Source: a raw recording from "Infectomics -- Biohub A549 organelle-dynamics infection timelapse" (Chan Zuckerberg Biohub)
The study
Live A549 human lung adenocarcinoma cells carrying fluorescent reporters are filmed by light-sheet fluorescence and label-free microscopy in three conditions: uninfected, dengue virus (MOI 5) and Zika virus (MOI 5), with 81 fields per condition. The collection was made to follow organelle dynamics during infection.

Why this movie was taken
It is one of many fields of the uninfected control, to which no virus or vehicle was added. It was not chosen for what it shows and may be uneventful. Left panel: fluorescence, green = CAAX-mScarlet (plasma membrane), magenta = H2B-IFP (nucleus). Right panel: label-free phase of the same field, one plane. There are 11 frames, 120 min apart, from 5 h to 25 h after the other wells were infected (taking the archive's 'hours post perturbation' as the first frame); 0.260 µm per pixel. Fluorescence is a projection that may not span the full cell depth, shown with gamma 0.7 and fixed contrast; the brightest parts can saturate. Bleaching, drift and focus are uncorrected. Events shorter than 2 h can be missed. Fields of one well can overlap, so they are not independent replicates.

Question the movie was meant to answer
How do the shape, position, number, membrane and nuclei of uninfected cells behave over these 20 h, as a baseline for the infected wells?

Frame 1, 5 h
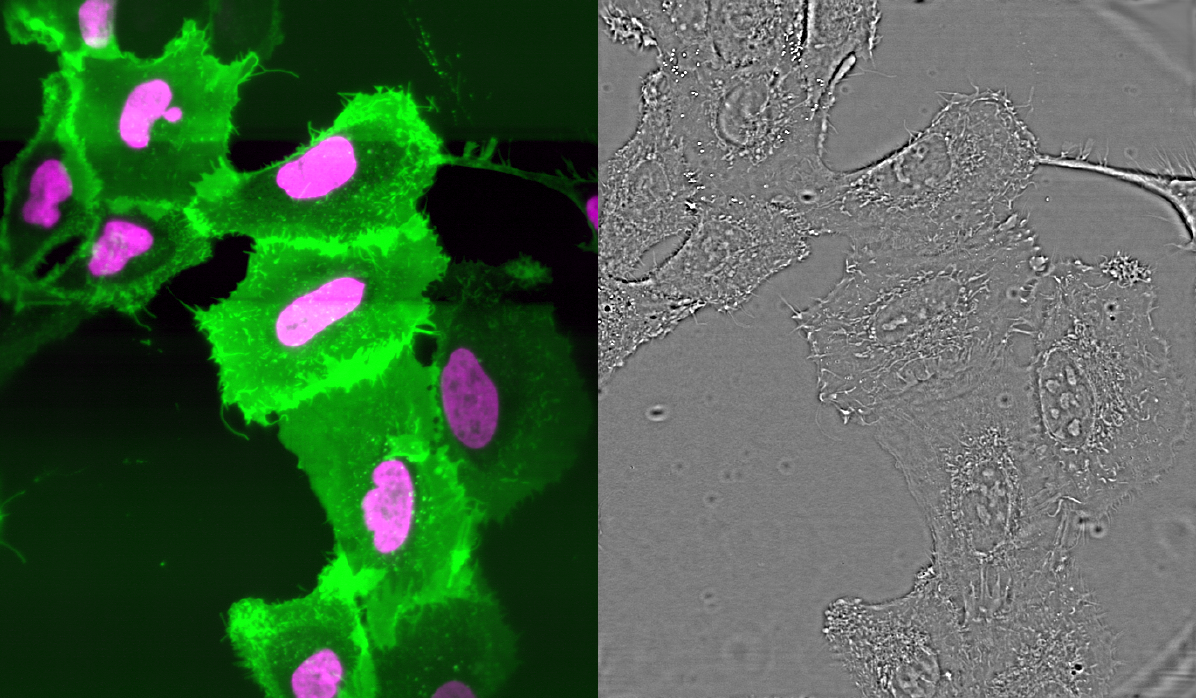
These are A549 cells, an epithelial line from a human lung adenocarcinoma, growing as a loose island with bare substrate still open to them. CAAX-mScarlet carries a lipid anchor that holds it on the inner face of the plasma membrane and some internal membranes, while H2B-IFP is built into chromatin and so reports nuclear shape, mitosis and chromatin condensation. Such cells normally crawl, trade contacts and divide roughly once a day; with no virus added, this field shows how much of that change needs no infection.

At 5 h the cells are well spread and all in interphase: about eleven nuclei, some cut by the field edge, have smooth chromatin without mitotic figures, and nucleoli appear as H2B-poor holes and as dense bodies in phase. Free edges bear fine spikes, probably filopodia and retraction fibres. The membrane reporter is strongest where neighbours meet, probably because their margins overlap or ruffle and stack membrane. One cell at the right stays tethered to the island by a long, thin process. Reporter levels differ between cells, probably through unequal expression. One nucleus carries a small chromatin bud on a neck, and others are lobed or indented, so irregular nuclei already belong to this baseline.

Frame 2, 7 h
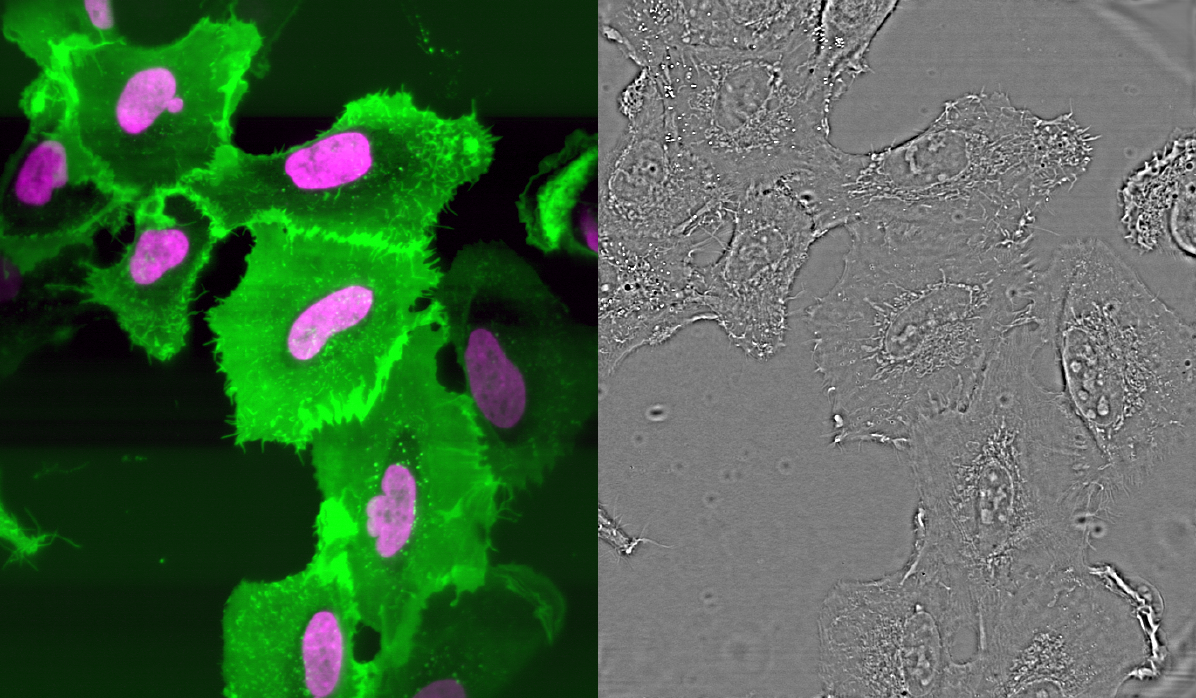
The cells are remodelling their contacts and crawling without dividing: no nucleus has condensed chromatin or become a mitotic figure. The right-hand cell has lost the long process that tied it to the island and now faces it with a thick, ruffled margin. The tether either detached and retracted or broke; two hours between frames hides which. Its former partner has pushed a ruffled, spiky protrusion into the space, probably by actin assembly at that edge.

In the upper-left group, one cell has advanced into open substrate with its nucleus, and gaps have opened behind it while narrow contacts hold. The two central cells stay joined, but the bright band between them and their upper neighbour has narrowed to a serrated seam, as expected if overlapping margins slid apart. At the bottom right, another cell has spread a ruffled lamella.

The chromatin bud persists on its nucleus, so it is not a momentary distortion.

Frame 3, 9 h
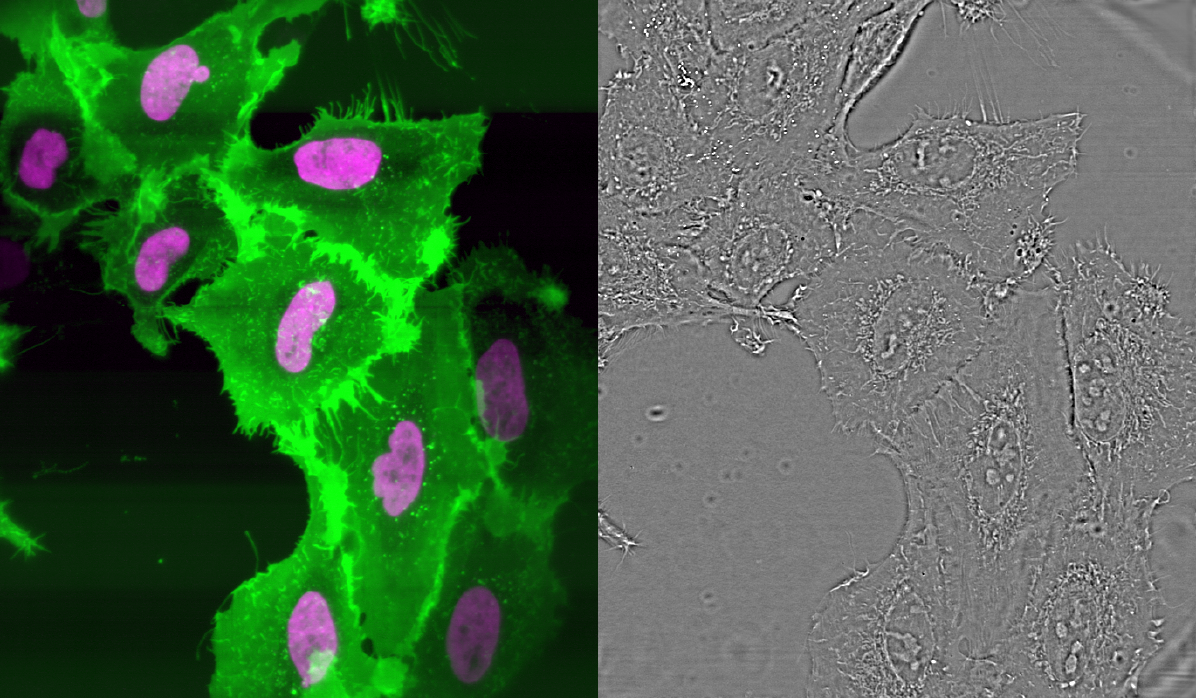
The cells are tightening the island, rebuilding contacts faster than they lose them, still without any mitotic figure. The gaps in the upper-left group have mostly closed, and the small cell there now reaches the upper central cell. The lower central cell borders the dim right-hand cell and the cell below it along one long seam, and the open space between those two has filled. CAAX signal overlies the edge of the dim cell's nucleus, probably a neighbour's lamella riding over it.

The upper cell has kept the ground its protrusion gained but settled the ruffled front into a thin, smooth-edged sheet. Its outer flank has drawn in and straightened beneath long fibres, probably retraction fibres. The upper central cell has rounded in outline, turned its nucleus upright and stacked bright, spiky membrane along its borders, as if its margin were retracting while adhesions held.

The cell that lost its tether has disappeared from view, probably by crawling out, since no remnant is visible. The lower-right cell, whose nucleus was until now cut by the field edge, has moved fully in, so cell number here partly reflects migration. The chromatin bud persists, and a much smaller one has appeared at the tip of the lower-left nucleus.

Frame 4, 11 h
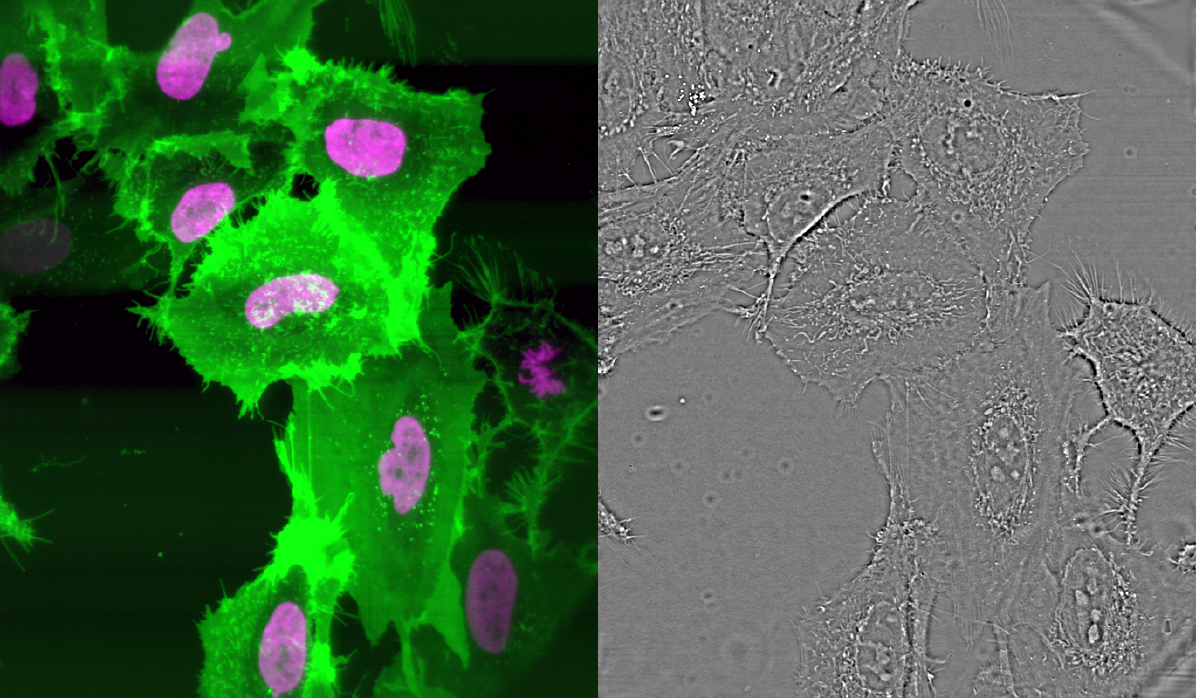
The first division of this series has begun: the dim right-hand cell has entered mitosis. At 9 h its nucleus was smooth, with nucleoli visible in phase. Now its H2B is a small, ragged clump with projecting arms and no nuclear outline, which fits prometaphase, with the envelope gone and chromosomes not yet aligned. The cell has drawn in its body, giving up the long seam with the lower central cell and leaving fringes of retraction fibres and thin arms. In other cells, such fibres hold rounding cells to the substrate and guide spindle orientation. Apoptosis is less likely, since there are no smooth chromatin balls or blebs.

The upper central cell has swung its nucleus crosswise and pushed a bright margin up toward the small cell; CAAX streaks over its nucleus are probably dorsal microvilli or folds. Its upper neighbour has filled the cleft beside it. The lower-left cell has heaped up membrane where it pulled back from the island. A dim cell that had shown only the rim of its nucleus at the left edge has brought it fully into view. The chromatin bud persists, and so does the tiny bud on the tip of the lower-left nucleus.

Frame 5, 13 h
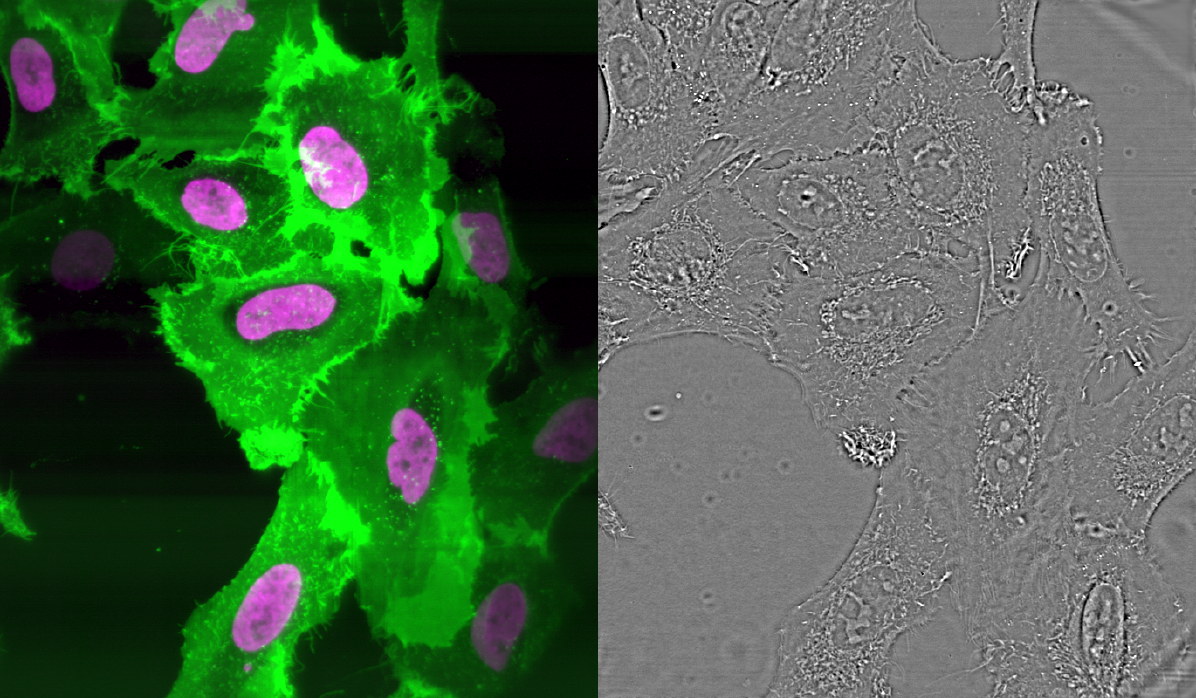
The dim right-hand cell has probably completed division within two hours. Its mitotic clump is gone, and two similarly dim nuclei now flank its former place, one up beside the upper cell and one down at the field edge. Both nuclei have smooth chromatin, with nucleoli visible in phase, and both cells have flattened, so these would be early G1 daughters that have respread and moved apart. The upper nucleus covers about 205 µm² against about 297 µm² for the mother's at 9 h, as expected of a young daughter. Anaphase and cytokinesis fell between frames, so an incoming cell cannot be excluded, especially for the edge nucleus, which is only partly in view. The re-formed nuclei support mitosis over apoptosis at 11 h.

The upper cell has drawn in its outer edge and turned its nucleus upright as the upper daughter occupies that space. CAAX covering part of the daughter's nucleus suggests a neighbour's overlapping lamella. The upper central cell has extended downward and lost most of the streaks over its nucleus. A dense ruffled knot marks where it meets the lower-left cell, which has lengthened toward it.

The chromatin bud persists. Where the lower-left nucleus carried a tiny bud at its tip, a separate speck now lies just beyond it with about 1% of that nucleus's H2B signal. It is probably a micronucleus, possibly shed in interphase, as live imaging has shown in other cells (PMC3206950), though in projection an existing one could simply have moved clear.

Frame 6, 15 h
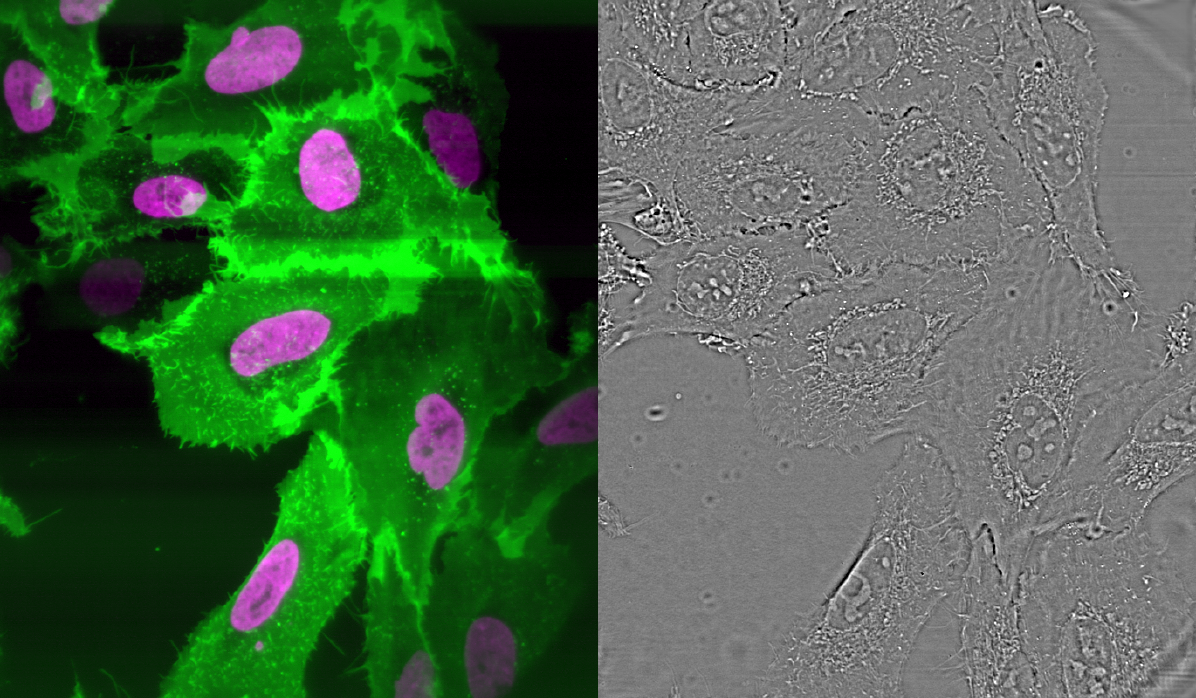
The island is closing its internal gaps by sliding and overlapping cell margins, with no mitotic figure. The upper and upper central cells have sealed the cleft between them along a long, spiky CAAX-rich seam, although light-sheet striping makes its exact brightness unreliable. The upper cell now reaches toward the small cell, and CAAX covers part of that cell's nucleus. The similar overlays on the upper cell's and upper daughter's nuclei have gone, which suggests overlaps that form and retract within hours.

The upper central cell has resorbed its ruffled knot and rounded its lower margin, while extending leftward to meet the approaching dim cell. The upper daughter has crawled up along the upper cell's flank, still spread and in interphase.

At the bottom, a dim cell has pushed a pointed process between its neighbours and brought its nucleus into view, so migration again raises the count. The chromatin bud now sits on the opposite flank of its nucleus, as if the whole nucleus had rolled or rotated, a motion cells can impose through their cytoskeleton. The lower-left speck has stayed near its nucleus, supporting a micronucleus.

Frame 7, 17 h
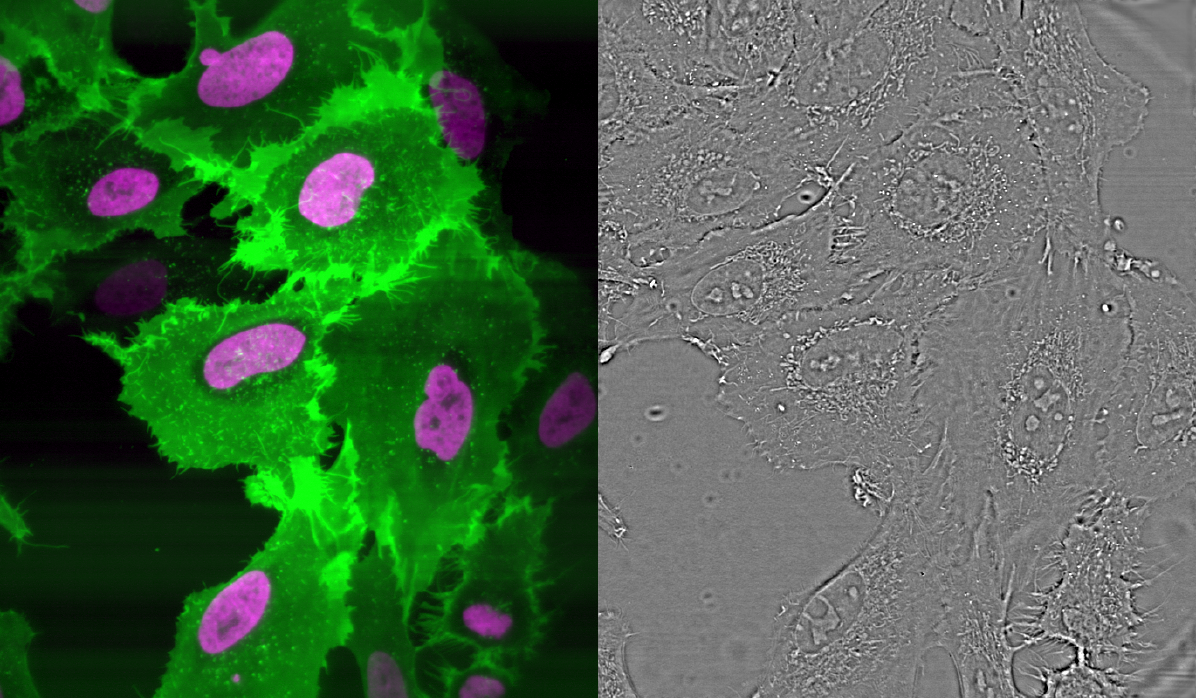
A second cell has probably divided, this time at the lower right. Its single interphase nucleus at 15 h has given way to two small, compact H2B masses, one above the other, and its broad sheet to contracted cell bodies fringed with retraction fibres, with a cleft between them in phase. This fits sisters soon after anaphase, around cytokinesis, before respreading. Fragmentation in apoptosis is less likely, with two similar masses and no obvious blebbing. A daughter born by 13 h could hardly divide again so soon, so this mother was probably a different cell.

The seam between the upper and upper central cells was short-lived. It has broken into narrow bridges as the upper cell drew in and heaped up spiky membrane, opening gaps beside the small cell, whose nucleus has lost its CAAX overlay. An overlay is back on the upper daughter's nucleus. The upper central cell has moved outward and met the lower-left cell at a dense ruffle. The chromatin bud and lower-left speck persist.

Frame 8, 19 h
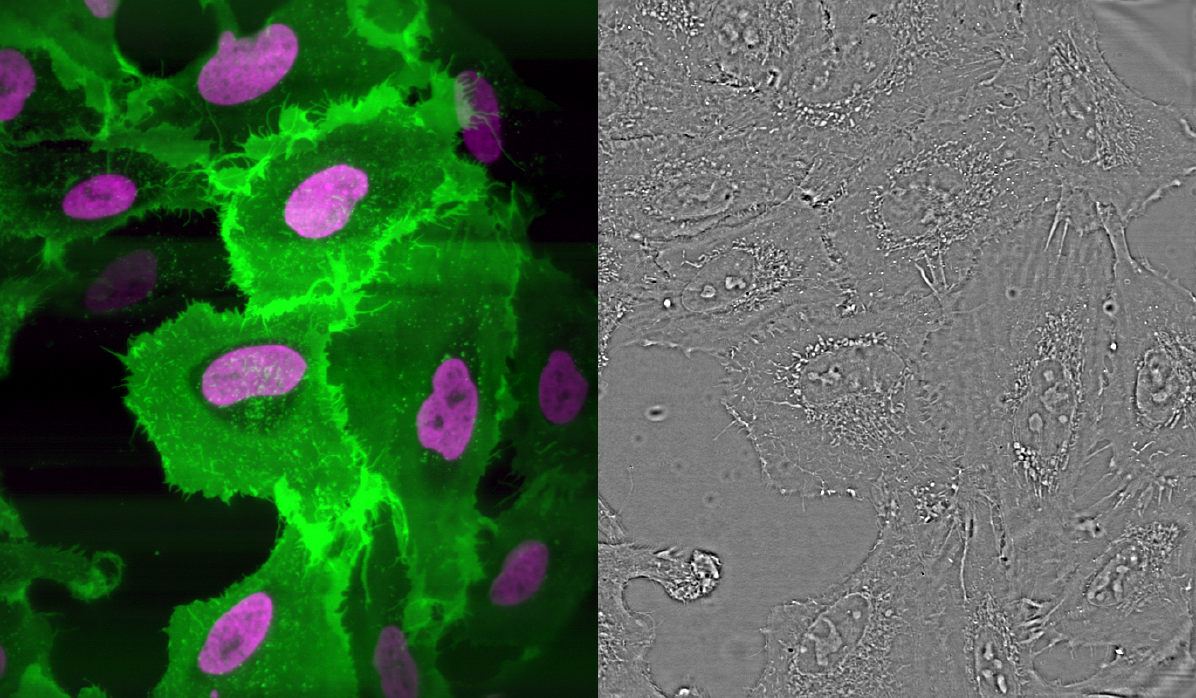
The lower-right cell has come out of mitosis. One of its two compact H2B masses has become an oval nucleus about twice as large, roughly 90 to 180 µm², with nucleoli in phase, and its cell has spread and lost most of the fringe of retraction fibres. This is chromatin decondensing and the cell readhering in early G1, and it strengthens the case for division over apoptosis. The sister is no longer visible and probably slipped past the nearby field edge.

The upper cell has reversed its retraction, spreading its heaped membrane into a flat sheet and resealing with the upper central cell along a continuous seam. The upper central cell has advanced downward and closed the cleft beside the lower central cell, so gaps here are reversible. Puncta beneath its nucleus may be endosomes or Golgi membranes.

At the lower left, an incoming cell has pushed out a process with a ruffled, knob-like tip, and below it a second, flat cell is spreading in. The chromatin bud is still a distinct knob, but a concavity has opened in the nucleus beside it, so this nucleus is being bent, perhaps by a neighbour or its own cytoskeleton.

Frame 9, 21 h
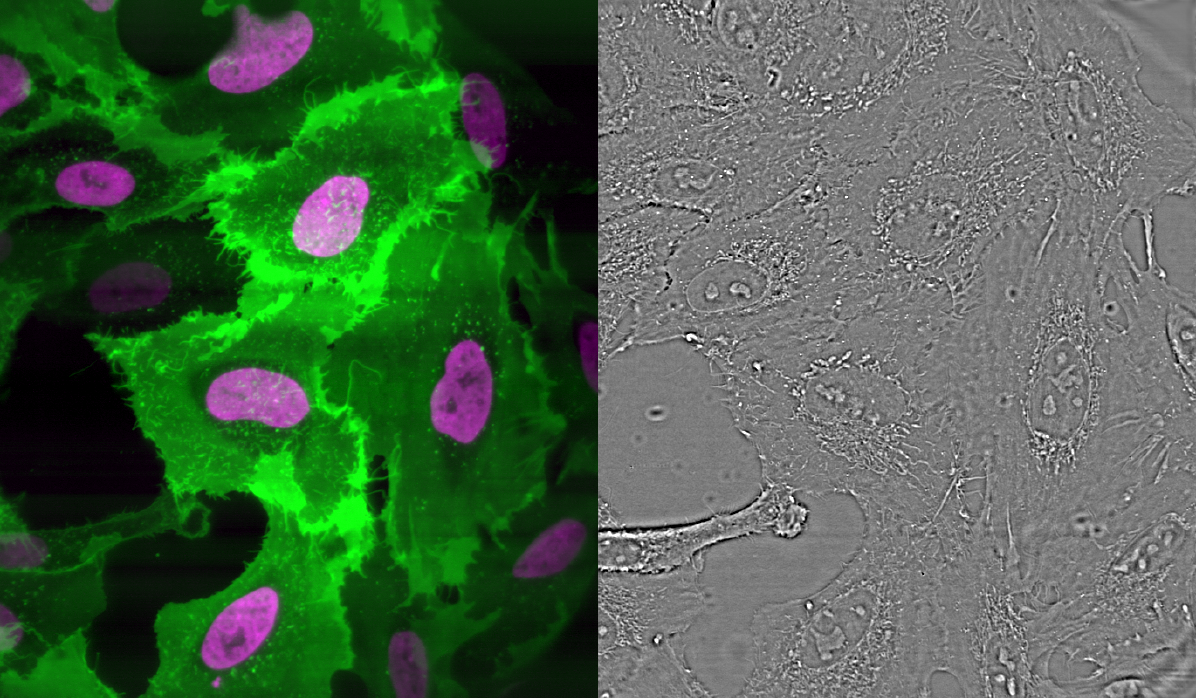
Two cells are colonising the open substrate at the lower left. One has lengthened its process toward the upper central cell, its ruffled tip now next to that cell's lower margin, and its nucleus has followed into view. This fits protrusion with the cell body drawn along behind, and the cell now splits the bare area into two gaps. The other is a flat cell with its own nucleus, spreading a broad sheet below the process.

The upper central cell has spread a pointed corner beneath the dim cell. Its narrow seam with the upper cell has broadened into a bright, folded zone, probably overlapping margins, and the lower-left cell's contact has flattened into a CAAX-rich flap reaching toward its nucleus. The cleft beside the lower central cell has partly reopened, crossed by thin strands. More CAAX streaks overlie the upper cell's nucleus, probably dorsal microvilli or folds.

No cell is in mitosis. The lower daughter of the first division has moved partly past the field edge. The nucleus with the chromatin bud has bent into a deep crescent, probably pressed by a neighbour in its hollow, and keeps the bud on one horn. The lower central nucleus has a shallower notch, while the lower-left speck persists.

